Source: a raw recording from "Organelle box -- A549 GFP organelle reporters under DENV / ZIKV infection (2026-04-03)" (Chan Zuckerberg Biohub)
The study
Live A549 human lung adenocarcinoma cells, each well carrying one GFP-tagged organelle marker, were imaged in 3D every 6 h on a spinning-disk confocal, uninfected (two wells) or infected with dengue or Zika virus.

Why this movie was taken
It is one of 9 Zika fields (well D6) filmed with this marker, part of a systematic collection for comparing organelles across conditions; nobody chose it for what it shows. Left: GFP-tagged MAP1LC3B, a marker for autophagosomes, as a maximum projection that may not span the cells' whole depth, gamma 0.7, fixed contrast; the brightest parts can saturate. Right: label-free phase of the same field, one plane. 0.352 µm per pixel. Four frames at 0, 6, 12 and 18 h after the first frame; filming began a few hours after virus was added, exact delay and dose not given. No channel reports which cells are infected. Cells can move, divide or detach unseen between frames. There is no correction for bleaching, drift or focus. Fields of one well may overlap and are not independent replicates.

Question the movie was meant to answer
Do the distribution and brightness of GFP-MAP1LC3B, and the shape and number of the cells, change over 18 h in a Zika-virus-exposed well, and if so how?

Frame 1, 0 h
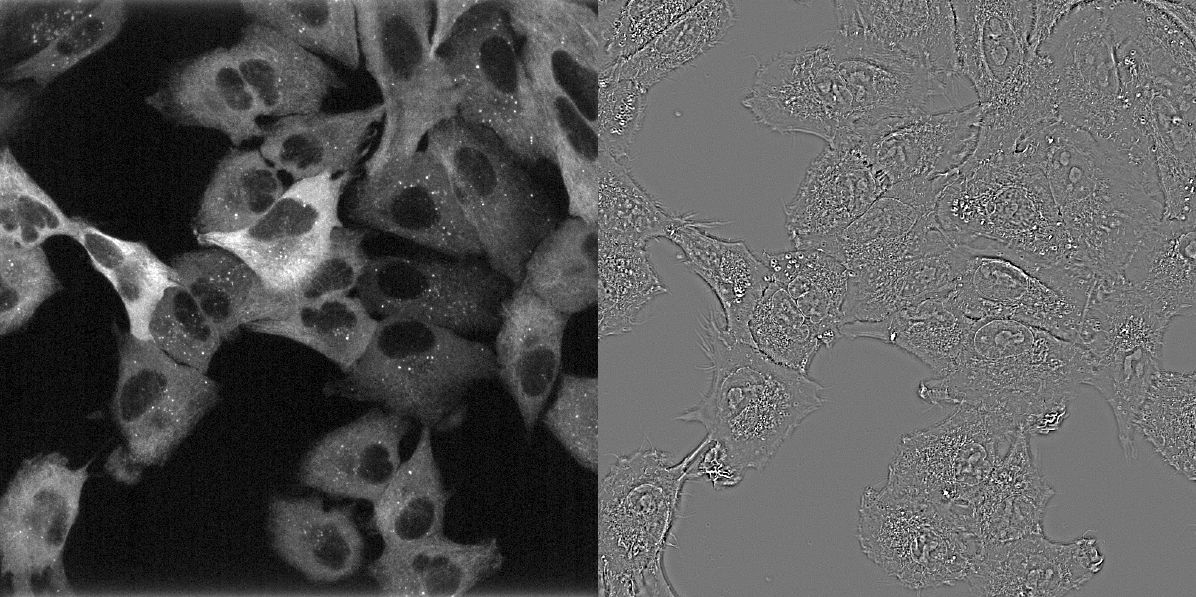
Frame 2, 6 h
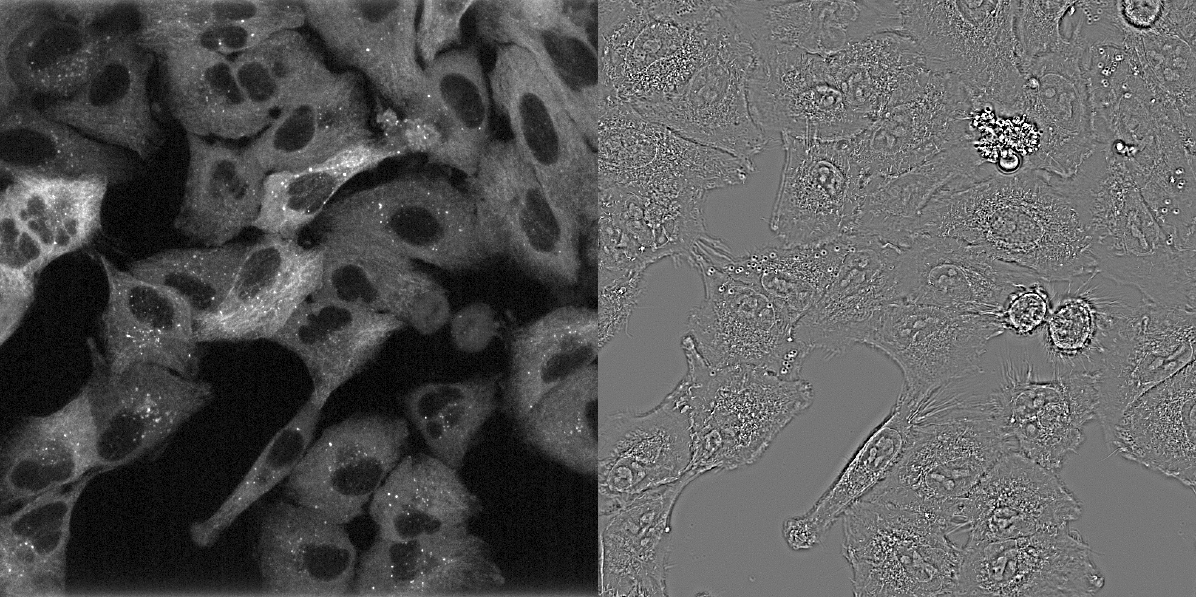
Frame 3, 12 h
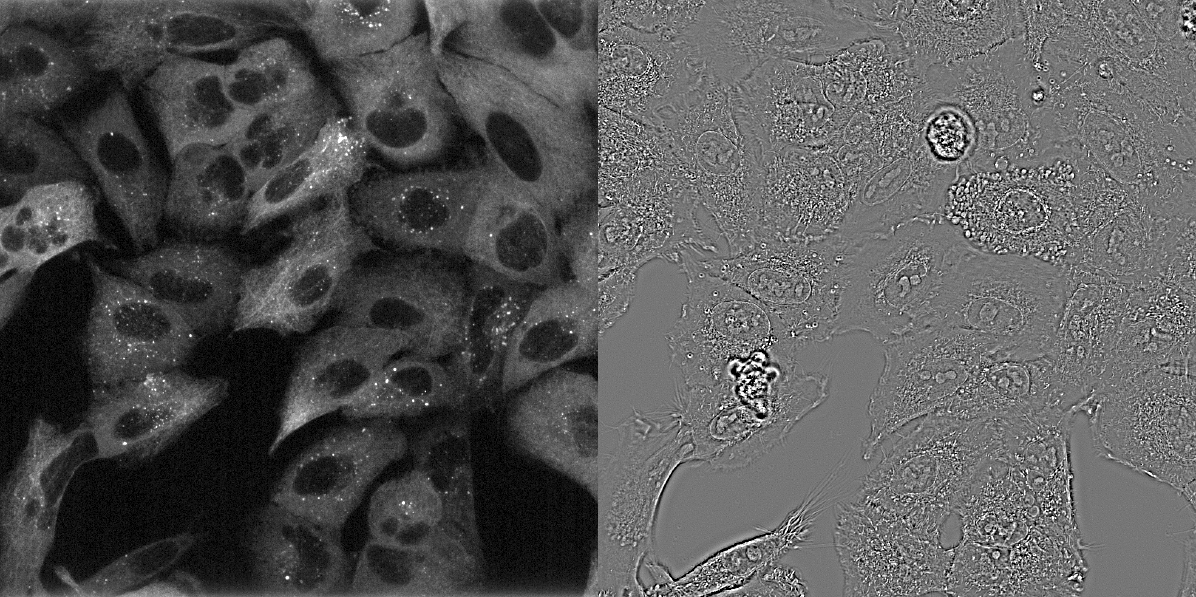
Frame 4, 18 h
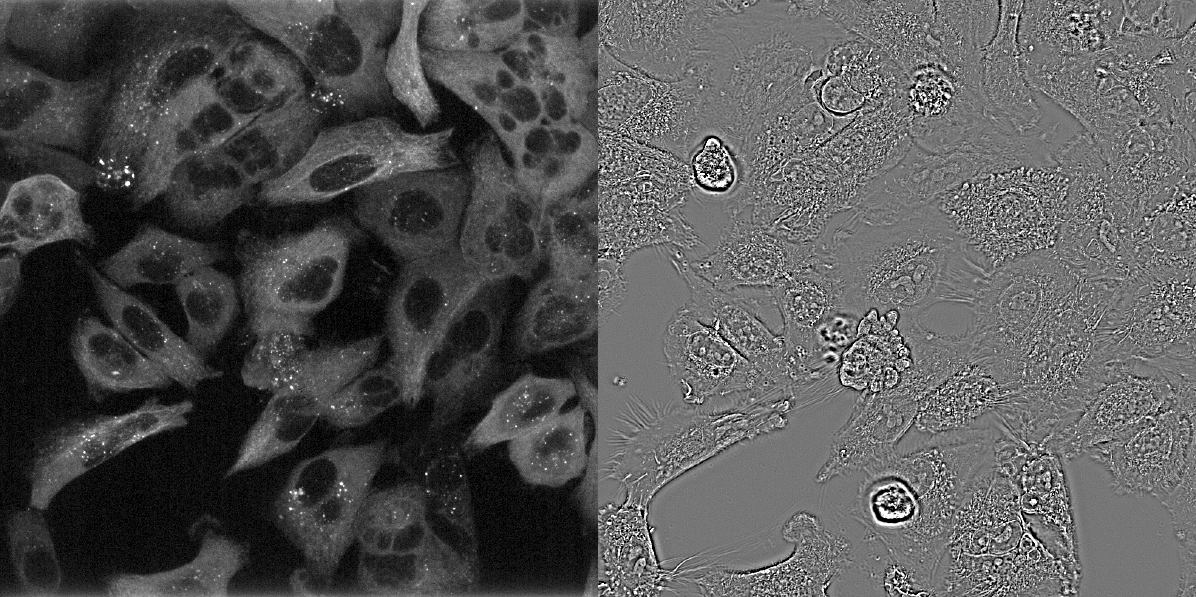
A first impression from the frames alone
One corpse may be followed from loose blebs to a compact, puncta-filled body at the tip of the same cell. At 6 h a cluster of blebs touches the tip of a bright, fibrous cell, and GFP there is lumpy rather than densely punctate. At 12 h a compact rounded body lies at nearly the same tip and coincides with very bright puncta. At 18 h a rounded body with bright puncta lies a short way off, and the tip has lost its cluster. If this is one corpse (inference), LC3 puncta developed after blebbing, and loose blebs compacted into a smooth body, which is not the usual direction of apoptotic fragmentation. Engulfment by the neighbour would explain both, because LC3 is known from other work to be conjugated to phagosomes holding dead cells. Release at 18 h would then be failed or partial engulfment. Separate deaths at one site remain possible.

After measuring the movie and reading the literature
Dying cell with LC3 spots, identity unproven
Three pictures six hours apart show a blebbing dying cell and then two compact, spotted bodies near one neighbouring cell, but nothing proves they are one body, spots were already present in the first picture, and the deciding tests of whether the neighbour swallowed it cannot be run on these flattened images.

Two tests that this claim needs cannot be run. Six-hour gaps prevent following one corpse, and a projection beside a single phase plane cannot show whether a body is inside its neighbour.

What is seen is one event. A bleb cluster touches the tip of a bright elongated cell at 6 h, a compact body overlaps that tip at 12 h, and a compact body lies off the cell at 18 h. The steps are 20 and 16 µm, with chance closeness of 5.5% and 8.2% under uniform placement. One corpse or several is about an even bet.

Puncta did not simply develop after blebbing. The 6 h cluster already holds 24, against 18 and 9 later, with peaks of 0.26, 0.29 and 0.26. In favour of the claim, summed punctate signal per area is half as high again at 12 h, where saturation hides part of the brightness. Across fields, 6 of 7 compact bodies exceed 95% of same-size discs in punctate signal, against 2 of 7 blebbed ones; by puncta count it is 3 of 7 against 3 of 7, and the bodies were picked by eye.

Whose puncta they are at 12 h is unsettled. All 9 of the brightest lie where the body overlaps the neighbour and none in the rest of the body; they are 6.6 times denser there than elsewhere in that cell, whereas fainter puncta are equally dense throughout the cell. Projection of the neighbour's cytoplasm could therefore have produced part of the 12 h picture. At 18 h the body has puncta with that cell gone, though its count is matched by 12.6% of discs. I favour puncta carried by the corpse at about 50%, neighbour's puncta projected at 30%, engulfment at 10% and autofluorescence at 10%; all are inference.

Two of my own arguments failed. Compact bodies have not lost diffuse GFP: 7 of 7 cores are brighter than their surround. The absent rim is weak evidence: the test misses faint added rims, and the 12 h body slightly exceeds its null (0.035 against 0.024), perhaps because of the neighbour's border.

Virus cannot be blamed. Two of 5 rounded uninfected cells were also high in punctate signal, no compact dead body was measured in uninfected wells, and wild-type A549 cells are reported as largely protected from Zika-induced death.

No paper comes with the record. The nearest work opened filmed LC3 recruitment after every inner-cell apoptosis in MCF10A cell-in-cell structures, with internalisation established. What is left as new is one unproven example, with no mechanism tested.

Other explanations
The four readings of the puncta are the best explanation and the next three.
Neighbour's own puncta projected onto the body at 12 h, no engulfment (about 30%): for, 9 of 9 bright puncta in the overlap, none off it, and equal low-threshold density across that cell. Against, bright puncta are 6.6 times denser in the overlap than in the rest of the cell, and the 18 h body has puncta without it.
Engulfment or partial engulfment with LC3 recruitment (about 10%): for, that same local enrichment, a 12 h edge signal of 0.035 above the null 95% of 0.024, and known LC3 recruitment to vacuoles of dead inner cells. Against, puncta at 6 h already; no rim at 18 h (0.005, null 0.027); puncta scattered through the body. The rim test barely responds to added rims below 0.1, so it excludes only bright rims, and the 12 h edge may be the neighbour's own border.
Autofluorescent or condensed debris (about 10%): no unlabelled control or second channel.
Identity rival, separate deaths or drifting debris (about 50%): for, several other raised bodies in the field at 18 h and unseen 6 h gaps; against, chance closeness of 5-8% per step, which assumes uniform placement.

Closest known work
Nearest: PMC7822940 (opened, passages). EGFP-LC3 time-lapse of MCF10A cell-in-cell structures: LC3 was recruited after inner-cell apoptosis in 100% of such vacuoles. Same: LC3 signal at dead cells with epithelial neighbours. Differs: internalisation was established there, not here. Left as new: only an unproven example in a Zika-exposed A549 well.
PMC3901117 (opened, passages): review; LC3 on phagosomes holding dead cells and on entotic vacuoles.
PMC9604538 (opened, passages): review; LC3 conjugation to single membranes, including on uptake of apoptotic cells and in nonphagocytic cells.
PMC11581207 (opened, passages): C. elegans polar bodies, LC3 homologue inside the phagolysosome; contrasts this with surface labelling in mammals. Interior signal is therefore not by itself evidence against a phagosome.
PMC6695441 (opened, passages): normal cell lines, including lung BEAS-2B, engulf dead cells; the passages read do not cover A549 or LC3.
PMC7349056 (opened, passages): Zika-infected RIG-I-knockout A549 cells shrink and bleb, wild type is largely protected; no LC3.
PMC5977252 (not opened; abstract): Zika raises LC3 dots in endothelial cells.

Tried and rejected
Global registration for drift: inconsistent between channels. Automatic body detection by phase variance: mixed with living granular cells, so bodies were chosen by eye. Rim test with synthetic rims as positive control: detects an amplitude of 0.1, not 0.03-0.05; one of two bodies exceeded the null. First host-density test used a loose box that may have included neighbours; repeated on the elongated cell alone at three brightness thresholds, with the same bright-puncta result each time. Soluble-GFP loss: measured and rejected. My first report's statement that punctate bodies are absent from uninfected fields is withdrawn: 2 of 5 rounded uninfected cells were high by signal, and no compact dead body was available there. Puncta outside bodies did not rise in this field (1.61, 1.48, 1.26, 1.28 per 1000 px). z-stacks, caspase, membrane and infection channels do not exist in this record.

